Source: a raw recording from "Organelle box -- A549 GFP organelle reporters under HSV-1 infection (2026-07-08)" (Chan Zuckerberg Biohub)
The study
Live human lung adenocarcinoma cells (A549), each well carrying one GFP-tagged organelle marker, are filmed uninfected or infected with mCherry-tagged herpes simplex virus 1 at MOI 3.

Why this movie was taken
It is one uninfected control field among 18 control (wells A3, D3) and 32 infected (wells B3, C3) fields with this marker, collected so organelles can be compared with and without virus. It was not chosen for what it shows. Top left: GFP-tagged TOMM70, a mitochondrial outer membrane marker, as a maximum projection that may not span the cells' whole depth. Top right: label-free phase, one plane. Bottom left: the virus's mCherry channel, one plane. Bottom right: Hoechst (DNA), one plane. Spinning-disk confocal, 0.351 µm per pixel. There are only 7 frames, at 0, 3, 6, 9, 12, 15 and 18 h after virus was added to the infected wells; cells can move, divide or detach unseen between them. Fluorescence is shown with gamma 0.7 and fixed contrast; the brightest parts can saturate. Bleaching, drift and focus are not corrected. Fields of one well may overlap and are not independent replicates.

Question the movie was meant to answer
Without infection, what do the mitochondria, nuclei and cell layer do over 18 h, as a baseline for the infected wells?

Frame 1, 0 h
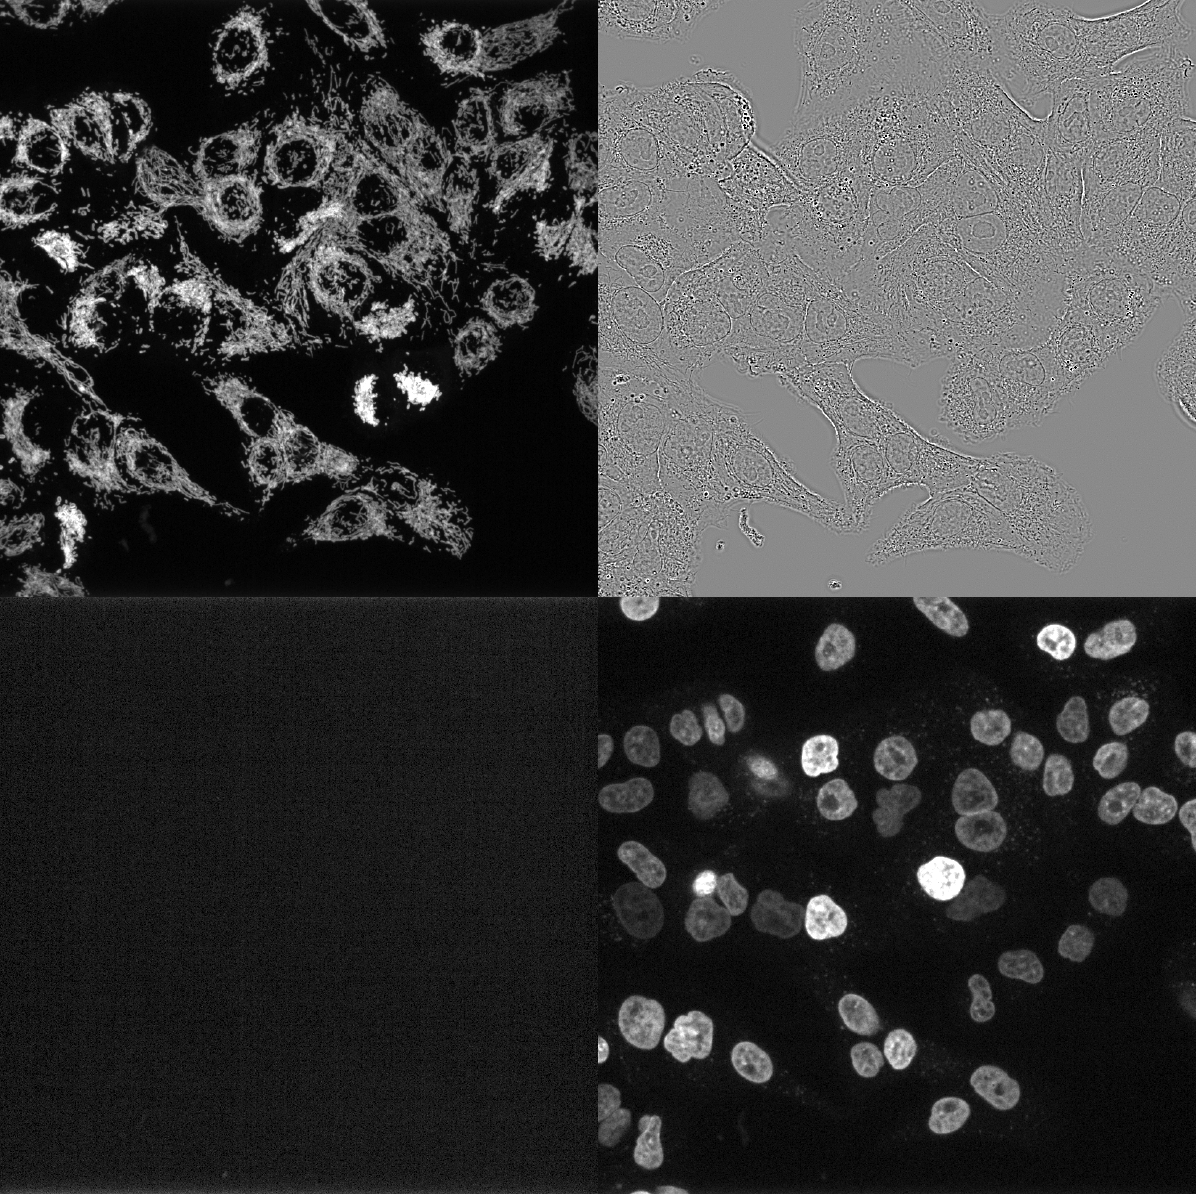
These A549 cells, an epithelial line from a lung adenocarcinoma, are growing as a spread, subconfluent sheet, with phase showing flat cells in contact and open substrate still to move into. TOMM70 is an import receptor on the mitochondrial outer membrane, so its GFP tag outlines the organelle but does not report membrane potential or respiration. In cells generally, mitochondria fuse, divide and travel along microtubules, matching their layout to cell shape and energy demand. HSV-1 is known to disturb this organization, and these uninfected cells show what changes without it. The mCherry channel holds only background, as expected.

At the start, most cells keep mitochondria as threads and short rods caged around the nucleus, extending into elongated processes. The cells are not uniform: a few gather theirs into dense, bright clumps to one side of the nucleus, including two beside small nuclei near the sheet's lower edge. This could reflect stress, recent division or high tag expression; one frame cannot decide.

Most nuclei are smooth and oval with textured chromatin, but some are lobed, and Hoechst brightness varies widely, probably from DNA content, dye uptake and focal height together. No clear metaphase or anaphase figure is visible, so most cells appear to be in interphase.

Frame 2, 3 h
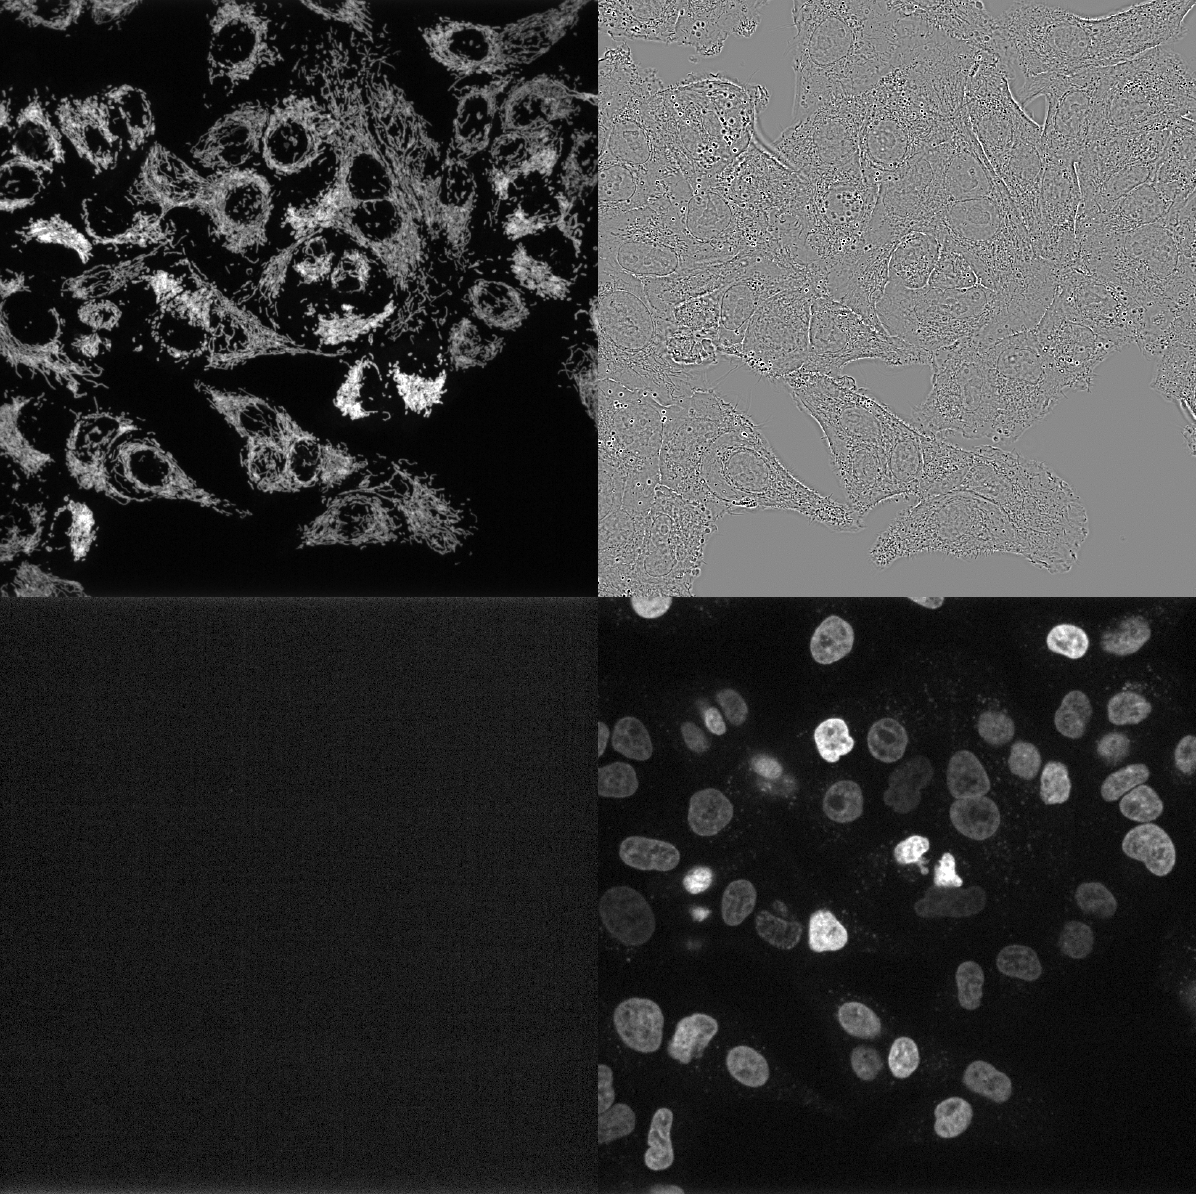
Division is under way in two places. One cell in the middle of the sheet has almost certainly divided. At 0 h it had a large, very bright nucleus, consistent with replicated DNA; now two small, bright nuclei lie side by side, each with its own mitochondrial cage, and phase shows two compact cells in contact. The mitochondria were thus shared, though mitosis itself fell between frames. A small Hoechst-positive fragment beside one daughter may be chromatin that segregated badly.

At the left of the sheet, a flat cell with a moderately bright nucleus at 0 h has been replaced by two rounded, granular bodies in contact. Each holds a compact mitochondrial cluster, one around small condensed chromatin and the other over a faint, probably out-of-focus body. This looks like telophase. The small, very bright nucleus just above belongs to a neighbour already present at 0 h. Nearby, a dim nucleus has coarse, condensed chromatin, possibly prophase.

Elsewhere, mitochondria stay threadlike while their layout shifts with cell shape. The paired dense clumps near the lower edge persist, with a few threads peeling out, so strong clustering belongs to the uninfected baseline. Cells have partly closed the gaps. One upper-left cell shows more conspicuous vesicles or droplets, of unknown nature.

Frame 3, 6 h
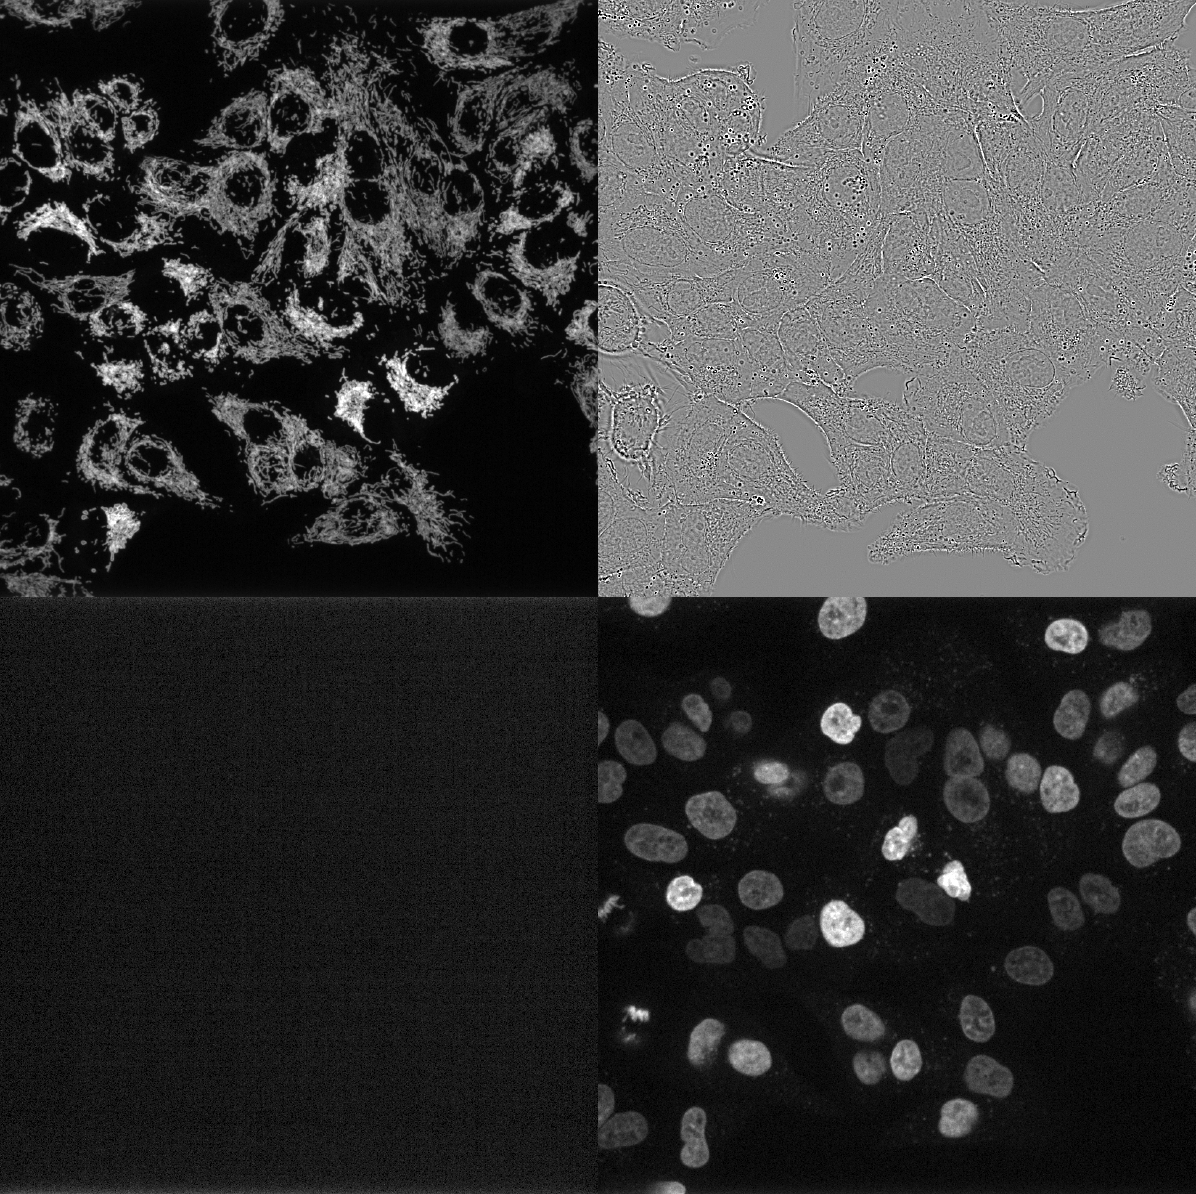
Two cells at the left edge of the sheet have entered mitosis. Both had large, smooth interphase nuclei at 3 h. Now phase shows them rounded up, and their Hoechst signal has collapsed into compact, jagged bars. The upper one resembles an oblique metaphase plate; the lower, with loose pieces beside its bar, is probably still aligning chromosomes. Their mitochondria, threadlike at 3 h, are now short pieces in a ring around the chromosomes. In other mammalian cells, phosphorylation of the fission protein Drp1 by CDK1-cyclin B does this, dispersing mitochondria for inheritance (PMC7998912).

Left of centre, the two rounded bodies of 3 h have become two flat cells with dim nuclei on either side of a straight border, so that division was completed within the interval. The dim nucleus with coarse chromatin beside them has probably divided as well, leaving two smaller nuclei in separate cells. The small, very bright neighbour above has roughly doubled its nuclear area within a threadlike mitochondrial cage. At upper left, two small nuclei with separate mitochondrial rings probably mark another division.

The central daughters have moved apart; their nuclei have enlarged somewhat but stay bright and irregular. The paired dense clumps are loosening into crescents with threads at their margins, favouring reversible clustering. Spreading cells have narrowed the gaps further.

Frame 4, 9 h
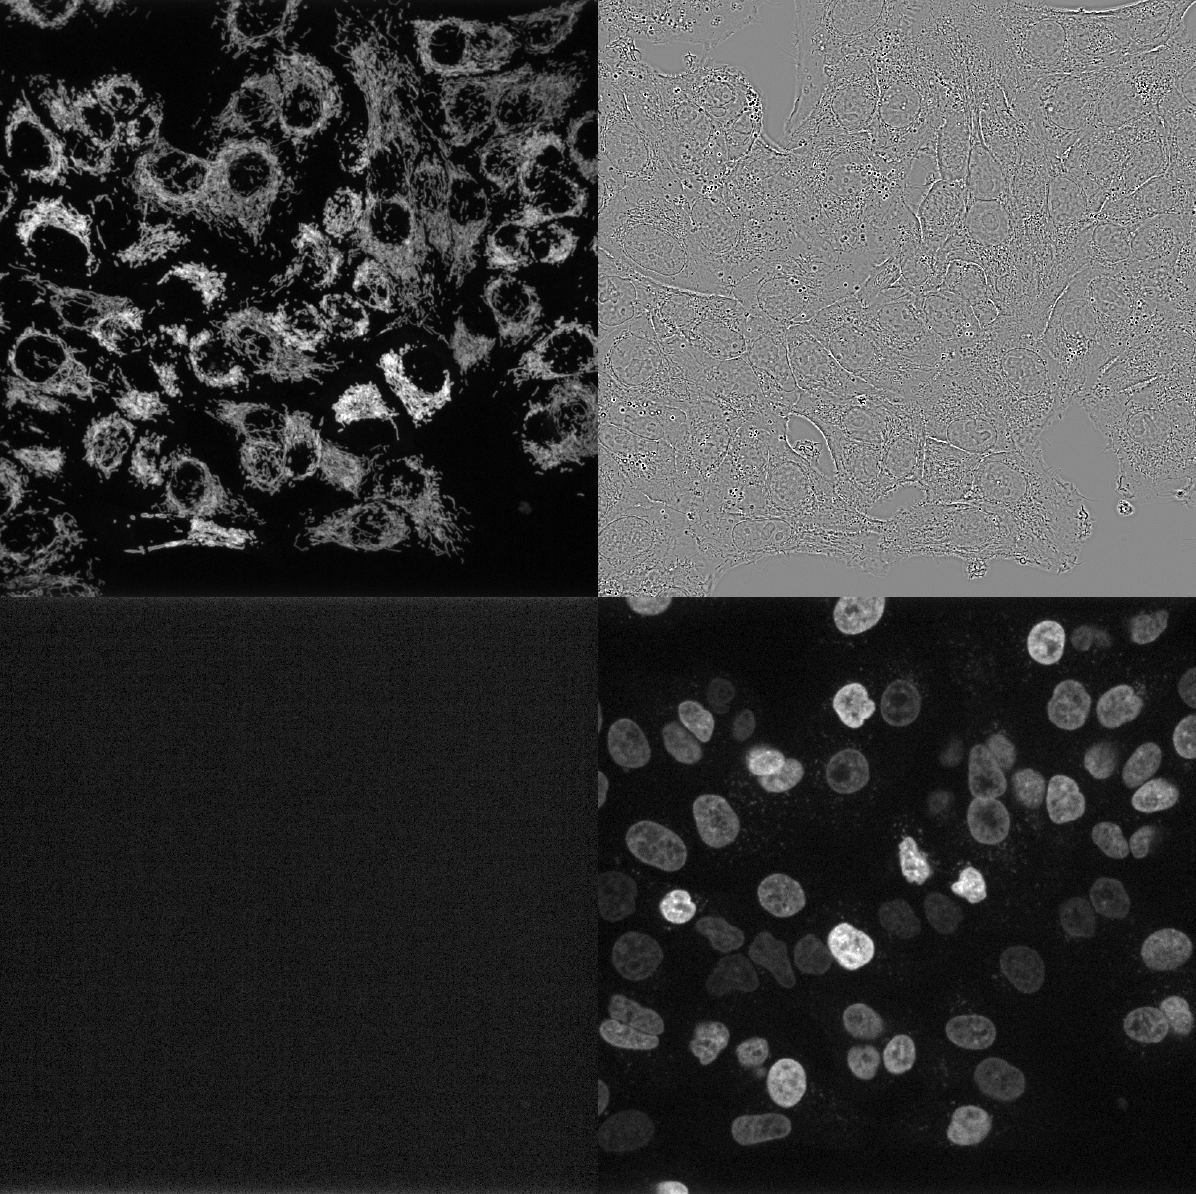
Proliferation dominates this interval. Neither mitotic cell at the left edge remains rounded or condensed: flat cells occupy the area, and two closely paired nuclei near the lower one's site are probably its daughters. Four more divisions probably fell between frames. At centre, upper centre and right, a single large nucleus has given way to two smaller ones; the central and right pairs have two mitochondrial rings of short rods, so both daughters inherited organelles. At lower left, the lobed nucleus has been replaced by two smaller ones in separate mitochondrial networks; a tiny Hoechst body beside one could be a micronucleus.

The new central and right nuclei are already smooth, whereas the older central pair stays bright and irregular six hours after first being seen and has stopped enlarging, at about 90 to 110 µm² each. Early G1 alone now explains that pair poorly; persistent compaction or stress is possible.

The dense clumps near the lower edge have loosened little since 6 h, so reversibility remains unproven. At the bottom margin, a stretched cell, probably one with clumped mitochondria earlier, now has unusually long, thick tubules along its axis, perhaps through fusion and alignment with cell shape. Cells have further closed the gaps, some arriving from the right.

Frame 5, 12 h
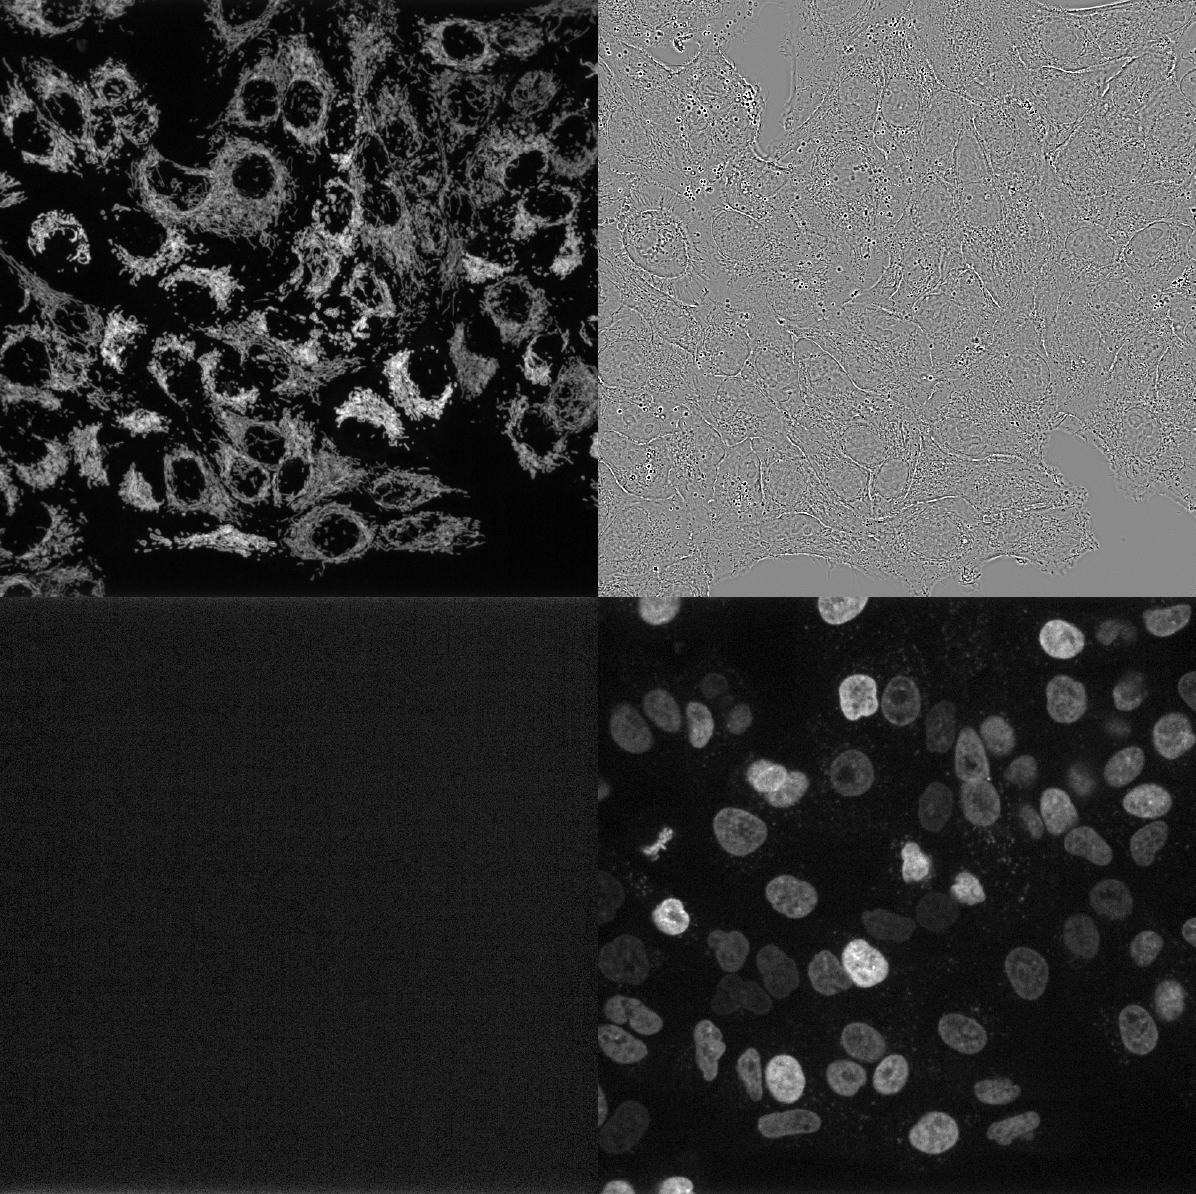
The layer keeps proliferating and sealing. At left, the cell with the large oval nucleus at 9 h is now in mitosis: its chromatin is a condensed, jagged bar resembling an oblique metaphase plate, and phase shows a rounded body with fine fibres radiating from it, probably retraction fibres that keep it anchored. Its earlier mitochondrial cap is now a partial ring of thick, curled pieces, less finely broken than in the 6 h mitoses, so fragmentation varies.

Near the lower-right edge, one large nucleus has probably divided into two smaller ones, each about half the mother's area and within a threadlike network. The upper-centre daughters' nuclei have enlarged, while the older bright pair remains compact.

Mitochondria at the centre include short, coarse pieces, mainly around dim nuclei that appeared by division between 6 and 9 h. They may be slow to rebuild a network after division; stress-driven fission is an alternative. The stretched bottom cell's long tubules have given way to shorter pieces, still aligned with its axis. The paired clumps persist as crescents beside smooth, intact nuclei, arguing against imminent death. Spreading cells have closed the small internal gaps.

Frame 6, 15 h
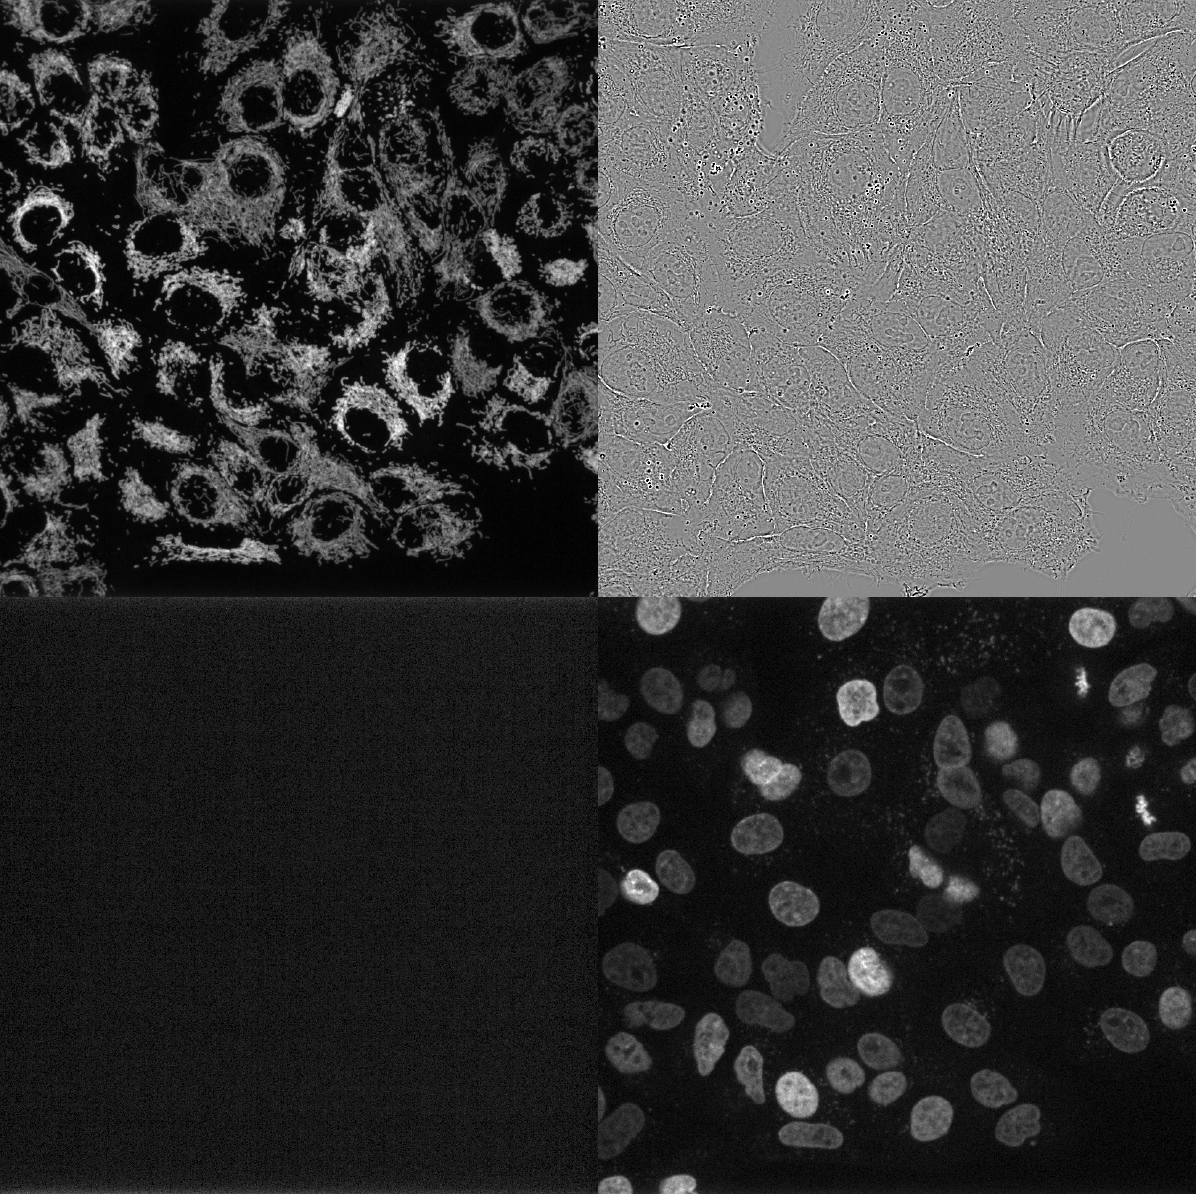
Division continues and is now concentrated toward the upper right of the sheet, where three cells appear to be in mitosis. Two have bright condensed bars resembling metaphase plates seen edge-on. Between them lies a fainter clumped figure, perhaps tilted or out of focus. Phase shows it and the lower bar in separate rounded bodies, so they are probably neighbouring mitotic cells rather than one anaphase. Both have rings of short mitochondria.

The left-edge cell in mitosis at 12 h has divided: two smooth nuclei lie in flattened cells, each with a bright mitochondrial crescent. Chromatin decondensation and re-spreading thus fit within three hours, making the still-compact central pair more unusual.

One of the paired dense clumps now nearly encircles its nucleus, strengthening the case for reversible clustering; the other remains a crescent. Short, coarse pieces persist in part of the centre, beside cells with rods and threads, so that state has not cleared. The stretched bottom cell keeps its mitochondria aligned along its axis, with somewhat longer tubules than at 12 h. Its network is being remodelled without other signs of damage. Spreading cells have filled the lower-right notch.

